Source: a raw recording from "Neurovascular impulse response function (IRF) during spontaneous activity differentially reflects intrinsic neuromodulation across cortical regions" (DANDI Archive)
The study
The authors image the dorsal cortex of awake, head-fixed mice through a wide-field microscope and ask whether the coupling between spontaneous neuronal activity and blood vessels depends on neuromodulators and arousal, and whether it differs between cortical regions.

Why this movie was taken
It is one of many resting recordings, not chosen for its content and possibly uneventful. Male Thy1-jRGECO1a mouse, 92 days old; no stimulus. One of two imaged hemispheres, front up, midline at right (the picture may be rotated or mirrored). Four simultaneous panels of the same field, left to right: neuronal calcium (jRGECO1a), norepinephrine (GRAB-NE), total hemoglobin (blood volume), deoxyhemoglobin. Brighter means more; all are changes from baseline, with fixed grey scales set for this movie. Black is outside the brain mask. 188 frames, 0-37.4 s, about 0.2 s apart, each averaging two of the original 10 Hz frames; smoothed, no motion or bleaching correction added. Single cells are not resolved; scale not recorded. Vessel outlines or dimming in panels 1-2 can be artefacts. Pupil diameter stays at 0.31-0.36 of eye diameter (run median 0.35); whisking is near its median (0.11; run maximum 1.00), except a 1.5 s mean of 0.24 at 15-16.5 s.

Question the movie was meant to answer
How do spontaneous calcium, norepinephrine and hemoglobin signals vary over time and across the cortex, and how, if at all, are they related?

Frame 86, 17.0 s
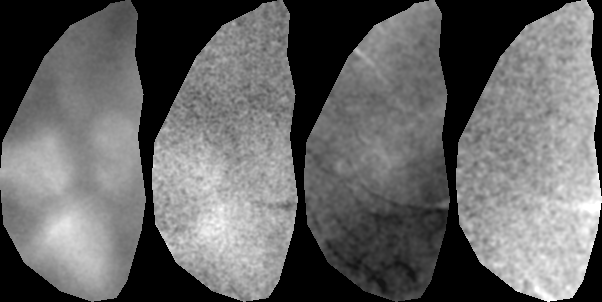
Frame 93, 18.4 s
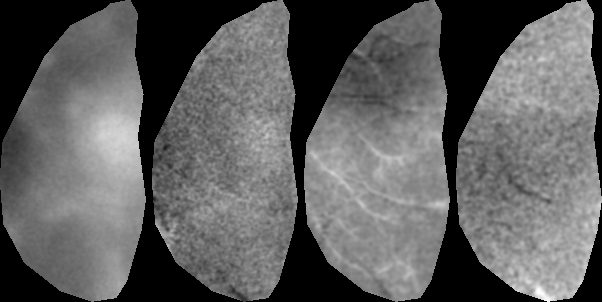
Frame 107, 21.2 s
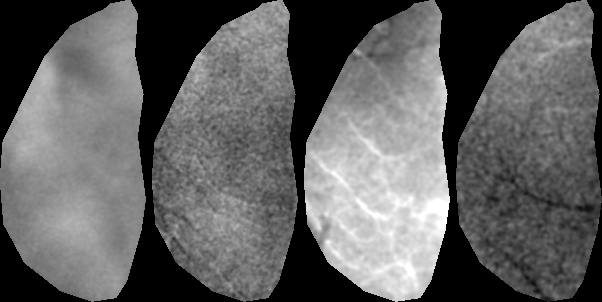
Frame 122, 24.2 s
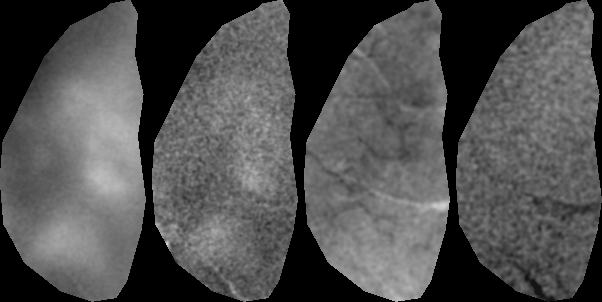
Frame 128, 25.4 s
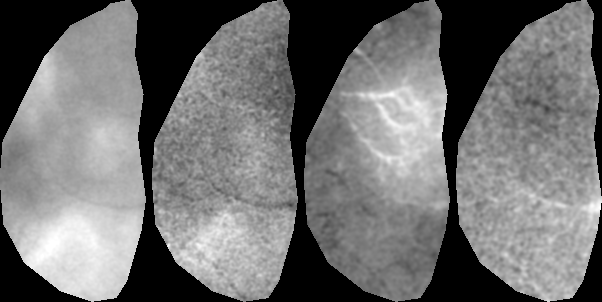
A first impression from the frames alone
One oblique anterior vessel stays full while the vessels and tissue beside it are constricted. At 18.0, 18.4, 19.2 and 20.2 s this vessel holds extra blood although the surrounding front is depleted and the neighbouring transverse artery is narrow. By 21.2-22.4 s it is still visible farther inward. It was also the first to stand out at 12.8-14.8 s, and was selectively dark at 9.6 s when other arteries were near baseline. Other work shows that dilation can be conducted upstream along arterial walls, so it may be a trunk widening for distant, more central or posterior demand. It could instead be a meningeal or skull vessel independent of cortex. Either would help explain why local calcium predicts almost nothing anterolaterally. The deoxyhemoglobin panel shows no matching line, which makes an ordinary vein less likely.

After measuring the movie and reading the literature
Steady vessel offset, not a vessel staying full
A slanting vessel that seems to stay full while its neighbours narrow carries nearly the same brightness offset throughout this clip and rises and falls one-for-one with the tissue around it, and in one other recording of the same mouse it is dark instead of bright, so what was seen is most likely a slow shift from the recording's baseline and not a vessel widening for distant demand.

The cause of this line could not be tested: the rest of the run, raw reflectance and depth were unavailable. What follows is one vessel in two recordings of one mouse.

Between 18 and 22 s an oblique vessel at the anterolateral edge looks bright while the front of the cortex is depleted and the transverse artery beside it is narrow. The line is real. It exceeds its flanks by about 0.5 uM of hemoglobin while the artery is about 0.4 uM below its own at 18-20 s, and its offset is larger than in any of 300 same-shaped tracks placed elsewhere.

It is not an event. The middle is brighter than its flanks in 188 of 188 frames, equally so in depleted and full tissue, and its hemoglobin follows the tissue one for one plus 0.37 uM. Three stretches of it do not fluctuate together (r 0.04-0.17, artery halves 0.98). The cited window is among the clip's highest, but by only about 0.1 uM in the middle. The eye picks the vessel out because everything else has dimmed. The dark mark at 9.6 s belongs to a hooked vessel sharing the lateral entry.

In the one other recording of this mouse opened, the line is dark in 188 of 188 frames, -0.46 uM, and runs into a venous confluence. Lateral shift would leave a bright-dark pair; the line has a single peak. Processing could produce it: the lab's published method references each pixel to its temporal average, so excerpting 37 s from ten minutes would turn a slow change into a fixed line. That is inference, and no drift is visible within the clip. Of seven vein stretches, four reverse sign between recordings as the line does and three do not.

Conducted dilation is not supported. No calcium site predicts the middle or inner vessel beyond surrogates here, although an added signal of 0.05 uM is detected. Against this, the edge segment does pass, but contains the hooked artery, and in the other recording the inner segment follows local calcium (r 0.64). The reader's refutation is met only trivially: in this clip neither local nor distant calcium predicts the vessel, because there is little to predict.

The vessel is not inert in general. In the other recording its stretches fluctuate together (r 0.52-0.75) and fall about 5.5 s after the pupil widens, but that is one main event. Vein or meningeal vessel remains undecided. Meningeal vessels that do not follow the cortex are known (PMC11931294; PMC4181491). Nothing new is established.

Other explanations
1. Upstream widening for distant demand, about 3%. No calcium site at 0-3 s lag predicts the middle or inner part beyond circular-shift surrogates (max r 0.37 vs 95th percentile 0.40; 0.31 vs 0.39; local -0.00 and 0.22). The two arteries reach 0.53 and 0.63 (95th 0.45, 0.56). An added artery-like signal of 0.05 uM is detected. Against my reading: the edge reaches 0.42 (95th 0.38) near (156,76), but it contains the hooked artery; in rec_16123997 the inner part reaches 0.67 (95th 0.42; local 0.64) and correlates 0.69 with the artery, so there it is contaminated by or follows local hyperemia; the middle does not (0.36 vs 0.53).
2. Meningeal/dural vessel (about 45%) or pial/bridging vein (about 40%). Meningeal: no HbR line, lateral entry. Vein: reaches a venous confluence in rec_16123997; offset sign shared with 4 of 7 vein stretches only.
3. Arousal-linked slow constriction, a lead only. In rec_16123997 contrast anticorrelates with pupil at about 5.5 s lag (r -0.69, -0.72; surrogate 5th percentile -0.61, -0.62). One main pupil event, 31 lags searched; not significant for whisking; absent in the main clip.
4. Focus, tilt or 525-nm-only reflectance drift, about 10% as the cause of the offset: would give HbT without HbR; not excluded.
5. Pial artery, about 2%: slope 1.00, no vasomotion in this clip.

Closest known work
Nearest: PMC11931294 (opened, passages): HbT of cortical artery, pial vein, draining vein and meningeal vein by optical spectroscopy in awake mice; meningeal vessels fall early at locomotion and do not overshoot. Same: surface vessels that do not follow cortical arteries. Differs: locomotion-triggered. Left as new: nothing established; at most a resting, slow offset of one unidentified vessel.
PMC4181491 (opened): most dural vessels constrict or do not respond during locomotion, while pial vessels dilate. Differs: two-photon diameters.
PMC7481125 (opened, passages): retrograde dilation of pial arteries, the reader's mechanism. Differs: no arterial dynamics here.
PMC11177117 (opened, passages): baseline definition that can produce fixed lines.
PMC4922613 (opened, passages): local and global hemodynamic components; vessels weighted differently from nearby pixels in pilot fits.

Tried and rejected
Conducted dilation: cortex-wide calcium search with surrogates and spike-in, negative for the middle and inner parts in this clip. 9.6 s dark mark as the same vessel: separate hooked vessel. Lateral motion: single peak fits better. Selective fullness in depleted tissue: offset independent of tissue level. My own claim that veins share the reversed sign: narrowed to 4 of 7 stretches. My own claim that the vessel is inert: narrowed to this clip, since it fluctuates coherently in rec_16123997. First track centres were about 2 px off and corrected; control track ctrl3 proved artery-like (SD 0.21) and is not a quiet control.

